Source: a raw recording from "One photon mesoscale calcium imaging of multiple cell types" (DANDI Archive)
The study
The collection holds widefield calcium imaging of mouse dorsal cortex with GCaMP6 in excitatory neurons (awake and anaesthetised mice) or in PV, SOM or VIP inhibitory interneurons (awake mice), so that cortex-wide activity can be compared across brain states and cell types.

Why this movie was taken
It is one of the anaesthetised excitatory-neuron recordings (mouse SLC09, also recorded awake). No stimulus or behaviour is recorded, and the clip was not chosen for its content. Both hemispheres are seen from above, front at the top. Left: 470 nm fluorescence, blood vessels dark. Right: 470 nm dF/F minus 395 nm (largely calcium-insensitive) dF/F, each against the pixel's median in this clip; brighter means more calcium, linear from -3.6% (black) to +3.0% (white). GCaMP6 reports pooled activity; single cells are not resolved. Each wavelength was taken at 10 Hz; three raw frames are averaged per movie frame (about 0.3 s), 200 frames, 0 to 59.7 s, an excerpt of a longer run. The right panel is smoothed, with dim and saturated pixels damped. No motion or bleaching correction; vessel-shaped changes and flicker outside the brain are residual blood or movement signals. Scale not reliably recorded; the picture may be mirrored.

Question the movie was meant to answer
Under anaesthesia, does the pooled calcium signal of excitatory neurons change across the dorsal cortex over the minute, and if so where, when and how alike in the two hemispheres?

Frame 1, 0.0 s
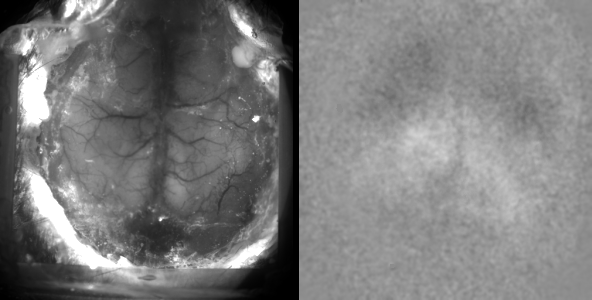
The dorsal cortex of this anaesthetised mouse is in a mild, uneven state, with excitatory populations slightly more active in medial and posterior areas than in frontal and anterolateral ones. Both hemispheres lie either side of the dark superior sagittal sinus, with veins draining into it. Excitatory neurons carry GCaMP6, so calcium entering during spiking raises fluorescence, pooled over many cell bodies, dendrites and axons. Recurrent circuits link neighbouring areas, callosal axons couple the hemispheres, and thalamic input drives both. In other work, anaesthesia often makes such networks alternate between depolarised, firing Up states and silent Down states, which can spread as slow waves; this recording probes whether and how such changes appear without a stimulus.

Calcium is now modestly above its median in medial parietal or retrosplenial cortex, strongest beside the midline in the left hemisphere as shown, while in the other a weaker band runs posterolaterally, probably toward visual cortex. Frontal and anterolateral cortex, probably motor and somatosensory, sits slightly below median on both sides. The hemispheres thus share a front-to-back contrast but not its details. The differences are small, and one frame cannot show whether activity is rising, fading or travelling; residual blood signal could contribute, notably along the sinus.

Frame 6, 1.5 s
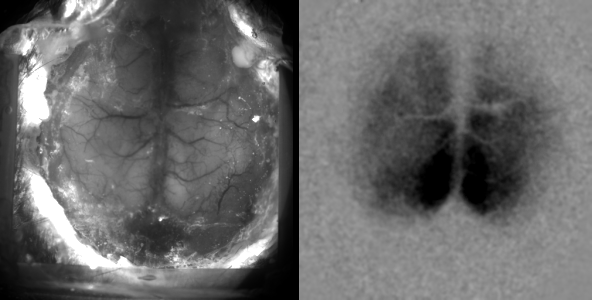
Excitatory populations in both hemispheres have dropped together into a low-calcium state, probably a widespread Down state in which firing pauses and GCaMP6 releases calcium as cells clear it. For the first 0.9 s activity stayed patchy: the posteromedial cortex dipped briefly and recovered, while calcium was raised laterally on both sides, as a broad band on the left as shown and a tighter focus on the right, probably in posterior somatosensory or parietal association cortex. The decline was then fast. By 1.2 s it was deepest in posteromedial, probably retrosplenial, cortex while lateral edges were still slightly raised; by 1.5 s it reached lateral and frontal areas.

The near-mirror symmetry suggests callosal coupling or shared thalamic or neuromodulatory drive, which this movie cannot separate. The sinus and its veins fall less than the tissue between them, as expected if GCaMP-expressing cortex is losing signal, though incompletely corrected blood signal may contribute. Indicator decay means spiking probably fell earlier than calcium.

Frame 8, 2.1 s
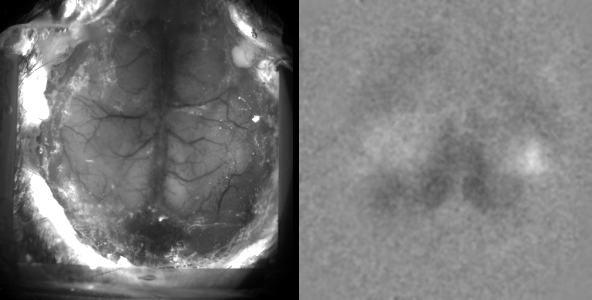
Excitatory populations across both hemispheres have left the low-calcium state almost together, probably a Down-to-Up transition in which recurrent and thalamic excitation restarts firing and calcium enters again. The low state held through 1.8 s, its deepest part spreading slightly in the right posteromedial cortex as shown. Within the next 0.3 s most of the cortex returned to near its median. Such a fast rebound fits renewed spiking, since GCaMP6 brightens faster than it decays.

Recovery is uneven: lateral cortex, probably posterior somatosensory, has overshot its median, as a broad patch on the left and a tight focus on the right, much where calcium was raised before the decline. Retrosplenial and probably visual cortex still lag below median. Lateral networks may therefore restart first, but one frame cannot distinguish a travelling wave from stronger local firing. The veins' contrast vanished as the tissue recovered, supporting a mainly tissue-borne signal, though blood contributions remain possible.

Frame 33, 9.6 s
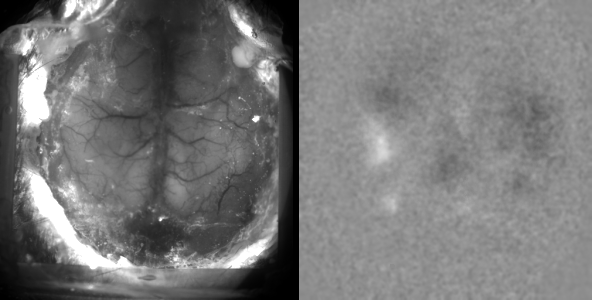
Excitatory populations moved from patchy activity through a broad rise into another cortex-wide low state, probably a Down state, and then restarted in stages. At 2.7 to 3.0 s a band of frontal and somatosensory cortex was low on both sides while posterolateral, probably visual, cortex was raised. By 3.3 s calcium was raised across central and parietal cortex, with a medial focus on the left as shown and a posterolateral one on the right. This activity persisted and by 4.8 s covered nearly all dorsal cortex. At 6.0 s near-mirror foci appeared in anterolateral, probably somatosensory, cortex, with lowered calcium just behind them, suggesting coupled homologous areas.

From 6.9 to 7.2 s both hemispheres were low, retrosplenial cortex past the display's lower limit, while vessels stood out as less changed, again pointing to tissue signal. At 7.5 s paired lateral foci, probably posterior somatosensory, had already overshot their median while retrosplenial cortex was still low, repeating the lateral lead seen at 2.1 s. Retrosplenial cortex fell again at 7.8 s, then posteromedial cortex overshot at 8.4 s, more on the right, while frontal and lateral cortex was low. Restarting is therefore not a single sweep. Now most cortex is near median, but a left lateral focus has no right counterpart: widespread silencing looks bilateral, local activity less so.

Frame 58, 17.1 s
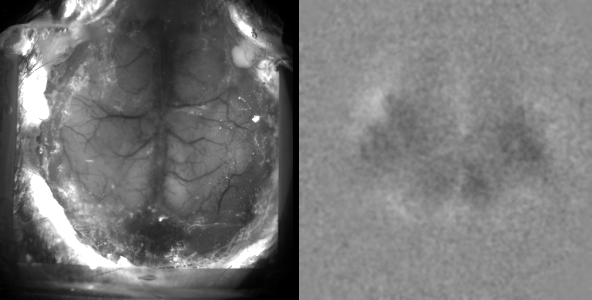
Excitatory populations entered a third cortex-wide low state, probably another Down state, then passed through a broad burst and a second, posterior silence. The decline began unevenly at 10.2 s, with left frontal and lateral cortex low as shown while a right lateral focus still fired. Parietal and lateral cortex had fallen on both sides by 10.5 s, and retrosplenial cortex was deepest by 11.1 s, when the front had also fallen. Recovery began in parietal cortex: at 11.4 s paired central foci were raised while retrosplenial and probably visual cortex stayed low. Retrosplenial cortex overshot its median by 12.0 s, with right posterolateral cortex lagging, and by 12.6 s calcium was raised across lateral and medial cortex on both sides.

A bilateral medial rise at 14.4 to 14.7 s ended abruptly, and by 15.3 s the posterior two-thirds of cortex was low while frontal and anterolateral margins stayed near median. The sinus changed little in either direction, strengthening the case for tissue calcium.

At 15.9 s frontolateral cortex was low on both sides, with raised bands behind it. Over the next 1.2 s the low zone shifted backward, step by step, into somatosensory and then parietal cortex, while a left anterolateral focus brightened. This fits a front-to-back wave, although neighbouring areas pausing in turn would look alike.

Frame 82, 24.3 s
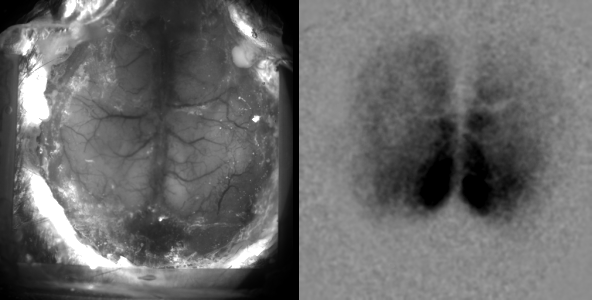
Excitatory populations passed through three widespread low states, probably Down states, with brief recoveries between them. At 17.4 to 17.7 s frontal, somatosensory and parietal cortex fell on both sides while probable visual cortex was largely spared; by 18.3 s the latter was raised, more on the left as shown. Retrosplenial cortex dipped at 18.6 s, and by 19.5 s frontal and anterolateral cortex was raised around paired low patches in probable somatosensory cortex.

At 20.4 s frontal, lateral and parietal cortex fell again while the posterior margin stayed slightly raised. The silence then moved back: by 21.0 s retrosplenial, parietal and visual cortex was deeply low as the front recovered, and at 21.3 s frontal and anterolateral cortex was above its median while retrosplenial cortex lay past the display's lower limit. This posterior low state held through 21.6 s; by 21.9 s it was shallower but included the front. Front and back can thus hold opposite states, and silencing can begin frontolaterally, unlike the posteromedial lead near 1.2 s.

Nearly all dorsal cortex was raised by 22.8 s. At 23.1 s a left posterolateral focus, probably visual, lacked an equal partner while retrosplenial cortex dipped again. Posterior cortex fell first at 24.0 s, with lateral cortex still raised. Retrosplenial cortex is now past the display's lower limit on both sides, while frontal cortex is only moderately low. Retrosplenial networks probably lose the most firing, although higher baseline activity or stronger GCaMP expression could also enlarge their drop.

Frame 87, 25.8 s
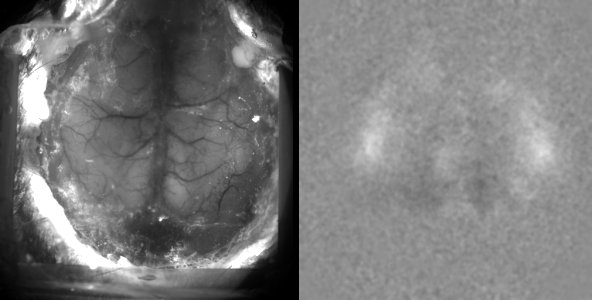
Excitatory populations left the cortex-wide low state in steps, ending with a near-symmetrical burst in lateral, probably somatosensory, cortex. Posterior cortex began to recover first and unequally: by 24.6 s left retrosplenial cortex had regained nearly half of its lost calcium while the right lagged, and left anterolateral cortex was still falling. Silencing and restarting can therefore overlap in different areas, and callosal coupling does not force identical recovery.

By 24.9 s most cortex was nearer its median, with a brief right lateral focus lacking a left partner. Recovery then stalled: parietal and lateral cortex stayed mildly low, and retrosplenial cortex dipped again at 25.5 s, more on the right, as a left focus appeared. Recurrent excitation was probably too weak to sustain firing everywhere.

Within the next 0.3 s, left lateral cortex switched from below to above its median as its right counterpart rose. Such paired onset fits callosal or shared thalamic drive, while posteromedial cortex is still near or slightly below its median, repeating the lateral lead seen at 2.1 s.

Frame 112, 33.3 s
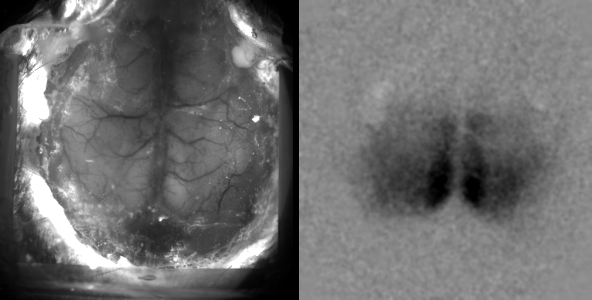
Excitatory populations built the lateral burst into almost cortex-wide activity, passed through two widespread low states, and ended in one confined to the posterior two-thirds of cortex, probably a regional Down state.

At 26.4 s lateral and frontal cortex fired strongly on both sides while retrosplenial cortex dipped, and this opposition returned at 27.3 s. By 27.6 s nearly all dorsal cortex was raised, retrosplenial cortex included. Paired posterolateral foci outlasted it at 28.2 s, and by 28.5 s somatosensory, parietal and retrosplenial cortex had fallen while probable visual cortex stayed near median.

The hemispheres then diverged. At 29.1 s left posterior cortex was low while right lateral cortex fired, and at 30.0 to 30.3 s most cortex was low but more deeply on the right, with left posterolateral cortex recovering early. Silencing too can thus be unequal, so shared input does not fix its depth on both sides.

Firing restarted in a left lateral focus at 30.6 s, then in paired parietal or somatosensory foci at 30.9 s, and broadened across central and posterior cortex by 32.4 s. Retrosplenial and lateral cortex dipped at 33.0 s, and within 0.3 s the posterior territory fell together, retrosplenial cortex deepest and near-symmetrical. Frontal cortex stays near median and a small left anterolateral patch is slightly raised, so silencing need not engage the whole cortex.

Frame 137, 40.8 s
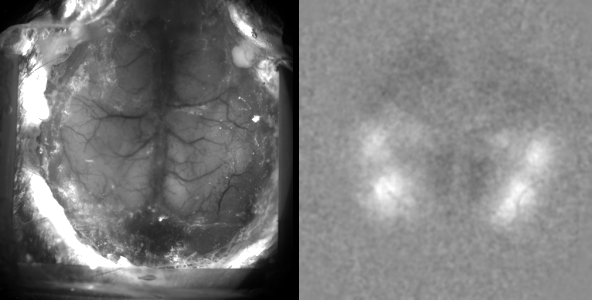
Excitatory populations passed through a run of brief low states, probably Down states, in which front and back often alternated, then shifted activity to lateral and posterolateral cortex. By 34.2 s frontal, lateral and parietal cortex had fallen deeply on both sides as retrosplenial cortex recovered, so the front was silenced later rather than spared. Posterior cortex fell again at 35.4 s, and by 35.7 s nearly all dorsal cortex was low, retrosplenial deepest and more so on the left, with right posterolateral cortex less affected. Retrosplenial cortex then restarted first: within 0.3 s it overshot its median, more on the right, while frontolateral cortex stayed low. It dipped again at 36.9 s and deeply at 37.8 s, when anterolateral cortex was raised on both sides.

A left parietal focus at 38.4 s was followed at 39.6 s by a smaller right one near its mirror position. A delay of 1.2 s is far too long for a single callosal relay; bursts under isoflurane spread across rat cortex within about 0.1 s (PMC7835516). The right focus was probably a separate event. At 39.3 s a low frontal and lateral rim surrounded raised retrosplenial cortex, and at 39.9 s a low state covered most cortex, sparing a right anterolateral focus.

By 40.5 s posterolateral cortex had begun to fire on both sides while the front was low. Now paired foci, probably somatosensory and visual, fire strongly while retrosplenial cortex is slightly low. A vessel crossing the right focus brightens less, supporting tissue calcium.

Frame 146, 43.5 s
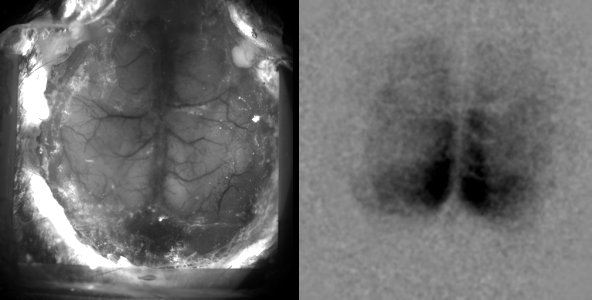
Excitatory populations moved through rapid, regional bouts of activity into another cortex-wide low state, probably a Down state. Retrosplenial calcium dipped on both sides at 41.4 s while lateral foci persisted, stronger on the right as shown. By 41.7 s activity had spread through parietal and somatosensory cortex and raised much of medial cortex too, so medial and lateral networks do not strictly alternate. This burst collapsed within 0.3 s, leaving retrosplenial cortex low. Fast GCaMP6 can follow such a fall, since half-decay times range from about 0.14 s for GCaMP6f to 0.65 s for GCaMP6s in transgenic mice (PMC4177405), but the variant is not stated here and residual non-calcium signal may contribute.

Retrosplenial cortex fired again by 42.6 s, almost symmetrically, while lateral cortex stayed near median. At 42.9 s lateral, parietal and posterolateral cortex fell together with anterior retrosplenial cortex, leaving only its posterior tips slightly raised. By 43.2 s those too were silent and retrosplenial cortex was deepest, with left anterolateral cortex still slightly raised; 0.3 s later the front had joined. Decline thus began across lateral and parietal cortex and reached posterior retrosplenial and then frontal areas, unlike the posteromedial lead near 1.2 s. The sinus remains less lowered than the flanking tissue, and the close pairing again fits callosal or shared thalamic drive.

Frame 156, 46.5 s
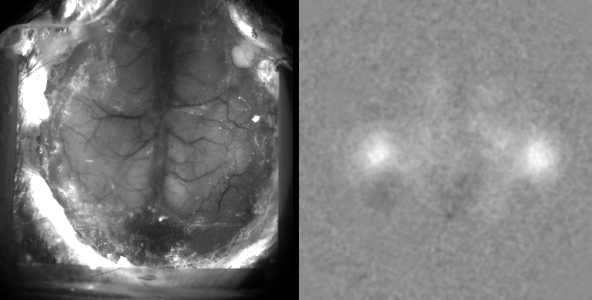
Excitatory populations left the cortex-wide low state in a stuttering way, ending in a strong, near-mirror burst in lateral, probably posterior somatosensory, cortex. By 44.1 s retrosplenial cortex had regained most of its calcium, but 0.3 s later it dipped again on both sides, less deeply than before. Restarted firing probably failed to sustain itself, as in the stalled recovery at 25.5 s.

Activity then returned regionally: at 45.0 s left anterolateral cortex was raised without an equal right partner, while posterolateral, probably visual, cortex was low on both sides. Paired foci at 45.6 s were mismatched, the right one lying closer to the midline, and they had weakened by 45.9 s as retrosplenial cortex dipped mildly.

Both lateral foci now fire strongly at matching distances from the midline. The right focus lies lateral to its predecessor, with a fainter band between, so activity may have spread or a neighbouring population been recruited. Homologous areas thus can fire together without always matching precisely, whether coupled by callosal axons or shared thalamic drive.

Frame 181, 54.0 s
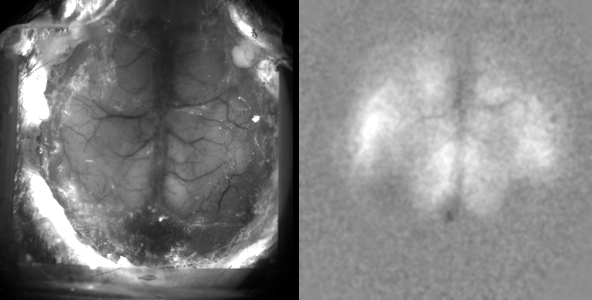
Excitatory populations carried the lateral burst across most of cortex, fell into a brief low state, passed through several seconds of regional activity, and finally held the strongest sustained high-calcium state so far, probably a cortex-wide Up state. At 46.8 to 47.1 s the paired lateral foci brightened, more on the right as shown, as calcium rose through parietal and retrosplenial cortex. By 47.7 s calcium had fallen over much of both hemispheres, deepest in right retrosplenial cortex, while a left posteromedial focus stayed raised. This sparing was brief: 0.3 s later posterior cortex was low on both sides, and paired central patches were already recovering.

Lateral, probably somatosensory, cortex was active on both sides at 48.9 s, but by 50.4 s mainly on the left. At 51.3 s frontal and lateral cortex was low while retrosplenial cortex was raised; by 52.2 s this had reversed, with retrosplenial cortex low inside a raised rim. At 52.8 s nearly all dorsal cortex rose, with a right lateral focus, and it stayed raised for at least 1.2 s, retrosplenial cortex peaking near 53.7 s. Now frontomedial, lateral and retrosplenial cortex are raised on both sides, strongest in lateral and retrosplenial cortex on the left, while posterolateral, probably visual, cortex has dropped out. Recurrent excitation and shared thalamic or neuromodulatory drive probably recruit these areas together. The sinus and its veins rise less than the tissue, favouring neural calcium, though residual blood signal may add.

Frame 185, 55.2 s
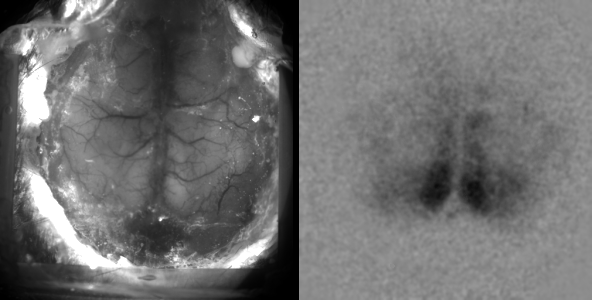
Excitatory populations ended the broad active state in two bouts, then fell into a low state led by posterior cortex, probably another Down state. At 54.3 s most calcium had returned toward its median, with right retrosplenial cortex as shown slightly low, while left frontal and lateral cortex and a left posteromedial focus stayed raised. By 54.6 s nearly all dorsal cortex had risen again, strongest in left retrosplenial cortex, so the Up state held since 52.8 s broke up and re-formed before it ended.

At 54.9 s retrosplenial and probably visual cortex were back near their median while frontal and lateral cortex remained raised on both sides. Within 0.3 s retrosplenial cortex dropped deeply and almost symmetrically, and the front lost its excess. Posterior networks probably stop firing first here, with shared thalamic or callosal input aligning the hemispheres. The sinus again changes less than its flanks, favouring tissue calcium. Swings this rapid are possible for a fast GCaMP6 variant but would be smeared by a slow one, so residual blood or movement signal may contribute.

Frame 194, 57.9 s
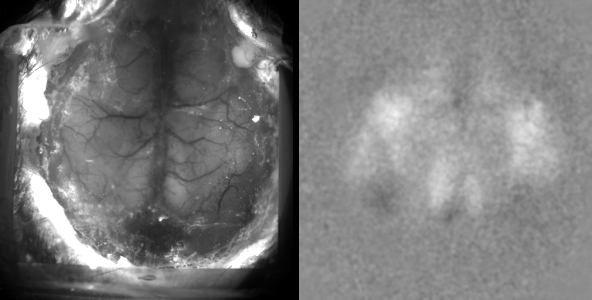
Excitatory populations left the posterior-led low state front first, then passed through two short, regional swings into a paired lateral and retrosplenial burst. By 55.8 s frontal and lateral cortex had overshot its median, more on the left as shown, while retrosplenial cortex was still low. Over the next 0.9 s the low zone moved forward in both hemispheres: by 56.4 s it lay across medial parietal cortex, with posterior retrosplenial cortex raised behind it, and by 56.7 s it had reached more anterior parietal and somatosensory cortex. Medial cortex therefore does not switch as one unit; silence may have travelled forward, or neighbouring networks paused in turn.

Lateral, probably somatosensory, cortex then fired on the left first at 57.0 s and almost equally on both sides at 57.3 s. At 57.6 s retrosplenial and parietal cortex was low again and the left lateral focus had faded while the right stayed strong. Within 0.3 s the left had returned, in a slightly more anterior position than the right, and retrosplenial cortex had switched above its median. The hemispheres thus took turns within one burst, so neither side consistently led; shared thalamic drive reaching unequally excitable hemispheres would fit, and callosal exchange is possible. Left posterolateral, probably visual, cortex stays near its median.

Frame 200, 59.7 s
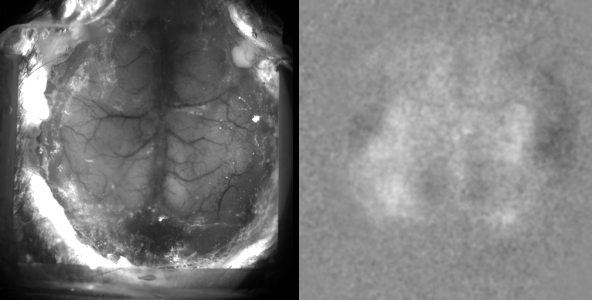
Excitatory populations stayed active through the last two seconds without a cortex-wide low state, as activity shifted from lateral and retrosplenial toward posterolateral, probably visual, cortex. Retrosplenial calcium faded by 58.5 s, more on the right as shown, while paired lateral, probably somatosensory, foci weakened at 58.2 s, more on the right, and then strengthened again. By 58.8 s moderate activity covered frontal, lateral and central cortex, and left posterolateral cortex, near its median at 57.9 s, had risen.

Posterolateral foci are now raised on both sides, larger on the left, while posterior retrosplenial cortex is near its median and the lateral margins have dropped, more on the right. The centre of activity did not move steadily backward, so separate local firing fits better than a single front-to-back wave.

Over the minute, then, excitatory calcium changed repeatedly without a recorded stimulus: widespread low states were largely bilateral and usually deepest in retrosplenial cortex, while regional bursts were often paired but unequal. Matching areas of the two hemispheres rose and fell together (correlations of about 0.85 to 0.99), with no lead longer than a frame. Callosal coupling and shared thalamic drive remain unseparated, and residual blood signal may contribute.

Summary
Excitatory neurons in the dorsal cortex drive one another through recurrent circuits, while callosal axons and shared thalamic or neuromodulatory input link the hemispheres. GCaMP6 reports their pooled calcium, which lags spiking. Without a recorded stimulus, this cortex alternated irregularly between widespread low-calcium states, probably Down states, and regional bursts of firing. From a mild, uneven state at 0.0 s, low states covering most of the cortex came near 1.5, 7.2, 10.8, 17.7, 21.3, 24.3, 30.0, 33.3, 34.2, 35.7, 39.9, 43.5, 48.0 and 55.2 s, each lasting about 0.3 to 1.5 s. Most were deepest in retrosplenial cortex, but those at 17.7 and 34.2 s lay mainly in frontal, lateral and parietal cortex. Front and back could hold opposite states: at 21.3 s posterior cortex was deeply low while the front was raised. Recovery often began in lateral or parietal cortex (2.1, 7.5 and 11.4 s), sometimes in retrosplenial cortex (36.0 s). Paired lateral bursts followed at 25.8 and 46.5 s and spread over nearly the whole cortex by 27.6 and 47.1 s. The strongest sustained high state ran from 52.8 to 54.0 s. By 59.7 s activity had shifted toward posterolateral, probably visual, cortex, with retrosplenial cortex falling back toward its median.

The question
Yes: pooled excitatory calcium changed repeatedly across the dorsal cortex, and the movie answers this clearly. The hemispheres were very alike: matching areas correlated at about 0.97 to 0.99 in retrosplenial and frontal cortex and 0.85 to 0.96 in probable visual, lateral and parietal cortex, with no consistent lead of either side at 0.3 s resolution. Light scatter, which in models can spread a deep source over 3 to 4 mm (PMC7647397), raises the likeness near the midline but hardly explains it for far lateral areas. Unequal moments did occur, as at 9.6 s (a left focus alone) and 30.0 s (a low state deeper on the right). Area names are inferred, and values are relative to each pixel's median. Calling these Up and Down states is inference. So is blaming anaesthesia: the awake recording of the same mouse also shows brief, largely bilateral low states, though shallower, so the pattern alone does not mark the anaesthetised state. Residual blood or movement signal may contribute, but the sinus changed far less than the cortex beside it.

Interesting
1. Retrosplenial cortex fell deeply but briefly below its median (21.3, 24.3 and 43.5 s), with falls larger than its rises. Its neurons may fire most of the time, with short, synchronous silences. The drops are clear, this meaning moderately likely. One of two other anaesthetised mice shows the same emphasis; in the other, lateral cortex falls most. Paired electrode recordings and GCaMP expression maps would test it against uneven labelling.

2. Silencing and recovery had no fixed order. Decline was medial-led near 1.2 s but frontolateral at 20.4 s; low zones shifted backward from 15.9 to 17.1 s and forward from 55.8 to 56.7 s. Several sites may start transitions, as reported for isoflurane bursts in rats, which begin at shifting foci (PMC7835516), and for barbiturate slow waves in mice, which travel from somatosensory to visual cortex or from visual to motor cortex (PMC5401891). I am moderately sure of the variable order, less of travelling waves. Phase or optical-flow analysis of all 10 Hz frames, then local optogenetic silencing, could test this.

3. Neither hemisphere led. In the burst from 57.0 s left lateral cortex rose first, both sides fired at 57.3 s, the left paused at 57.6 s and both returned at 57.9 s. Coupling through callosal axons or the thalamus probably acts faster than one frame here. Imaging at 50 to 100 Hz, before and after callosal or thalamic silencing, would be needed to separate them.

